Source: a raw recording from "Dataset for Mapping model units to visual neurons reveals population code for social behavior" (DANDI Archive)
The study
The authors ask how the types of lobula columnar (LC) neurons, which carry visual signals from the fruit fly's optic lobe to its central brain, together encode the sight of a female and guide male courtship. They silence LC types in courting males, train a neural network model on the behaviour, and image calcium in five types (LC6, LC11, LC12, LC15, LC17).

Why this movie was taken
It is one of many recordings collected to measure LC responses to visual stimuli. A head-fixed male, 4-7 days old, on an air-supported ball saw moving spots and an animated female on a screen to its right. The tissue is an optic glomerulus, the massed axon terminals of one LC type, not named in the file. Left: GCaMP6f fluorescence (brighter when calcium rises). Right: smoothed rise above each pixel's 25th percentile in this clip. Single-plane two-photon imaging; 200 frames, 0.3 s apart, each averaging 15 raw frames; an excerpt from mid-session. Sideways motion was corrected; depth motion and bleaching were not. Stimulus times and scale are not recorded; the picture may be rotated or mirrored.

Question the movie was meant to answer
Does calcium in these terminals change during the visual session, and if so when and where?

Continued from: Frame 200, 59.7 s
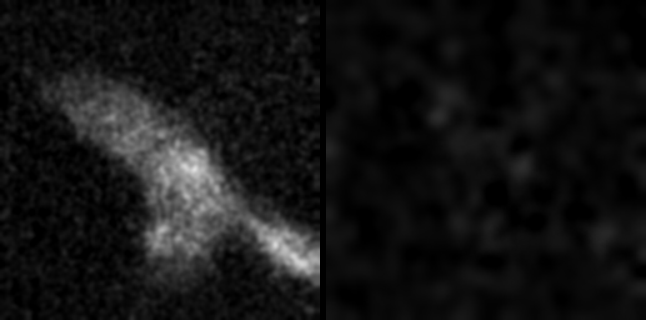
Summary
Each LC neuron pools local visual features in the lobula and sends an axon into this glomerulus, where depolarisation opens calcium channels at boutons and triggers transmitter release. The terminals rested at 0.0 s. A brief transient then peaked at 6.9 s along a chain of hot spots, with more than half of the glomerulus clearly raised, so it probably involved several neurons. Sparser, branching subsets followed near 16.2, 17.7, 23.4 and 27.0 s, each probably a small group of neurons firing. Most faded within about a second as pumps and exchangers cleared the calcium.

Two further broad responses probably recruited several neurons. One began at 27.9 s, was widest at 28.2 s at about the strength of the first event, was concentrated in a few boutons at 28.5 s and had mostly gone by 29.1 s, leaving the lower lobe slightly raised until about 33 s. The strongest, about twice as large, began at 38.7 s, spread by 39.0 s, surged around 39.9–40.2 s and had lost half or more of its rise in most terminals by 40.8 s. Weak, uneven calcium then lingered in the outer lower lobe until about 44 s. Faint local rises near 11.7, 36.9, 45.6, 47.7 and 52.5–53.7 s are hard to separate from depth shifts. The population ended at rest at 59.7 s.

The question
The movie answers the question partly. Calcium does change in these terminals, and the main times and places are clear. The frames at 16.2 and 17.7 s show sparse paths through the arm, central lobe and lower lobe; those at 6.9, 27.9–28.5 and 39.0–40.2 s show broad responses, strongest in arm and central-lobe spots and outer lower-lobe boutons. The quiet frames at 0.0, 15.3 and 59.7 s give the contrast. Linked rises across the glomerulus and strand favour real activity, although depth shifts make weak single-bouton changes uncertain. Without stimulus times or the LC type, the movie cannot show whether spots, the fictive female or spontaneous firing caused any event.

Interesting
First, the same routes recur. The pattern at 17.7 s closely repeats that at 6.9 s, and 27.0 s resembles it too, while the event at 16.2 s runs along the opposite side of the lower lobe and shares almost none of it. Particular groups of axons may therefore be recognisable within the glomerulus from event to event. I am moderately sure, because a depth shift could bring different axons into view; sparse labelling with volumetric imaging, while mapping receptive fields, would test it.

Second, the outer lower-lobe boutons fade late at 40.8 s and brighten again at 45.6 and 47.7 s. Their neuron may be driven more strongly, or these boutons may handle calcium differently. My confidence is low to moderate, because they also move in and out of focus. A co-expressed calcium-insensitive red marker would separate focus from calcium.

Third, the strand often stays raised after terminals fade, as at 8.4, 18.3 and 40.8 s; after the largest response it took about 1.4 s to halve, against roughly 0.6 s in the arm and central lobe. Thicker axons may clear calcium more slowly. I am only moderately sure: weak continued firing would look the same, and the strand reaches rest together with the lower lobe by 44.4 s. Brief optogenetic drive with fast imaging of both compartments would compare their decay.

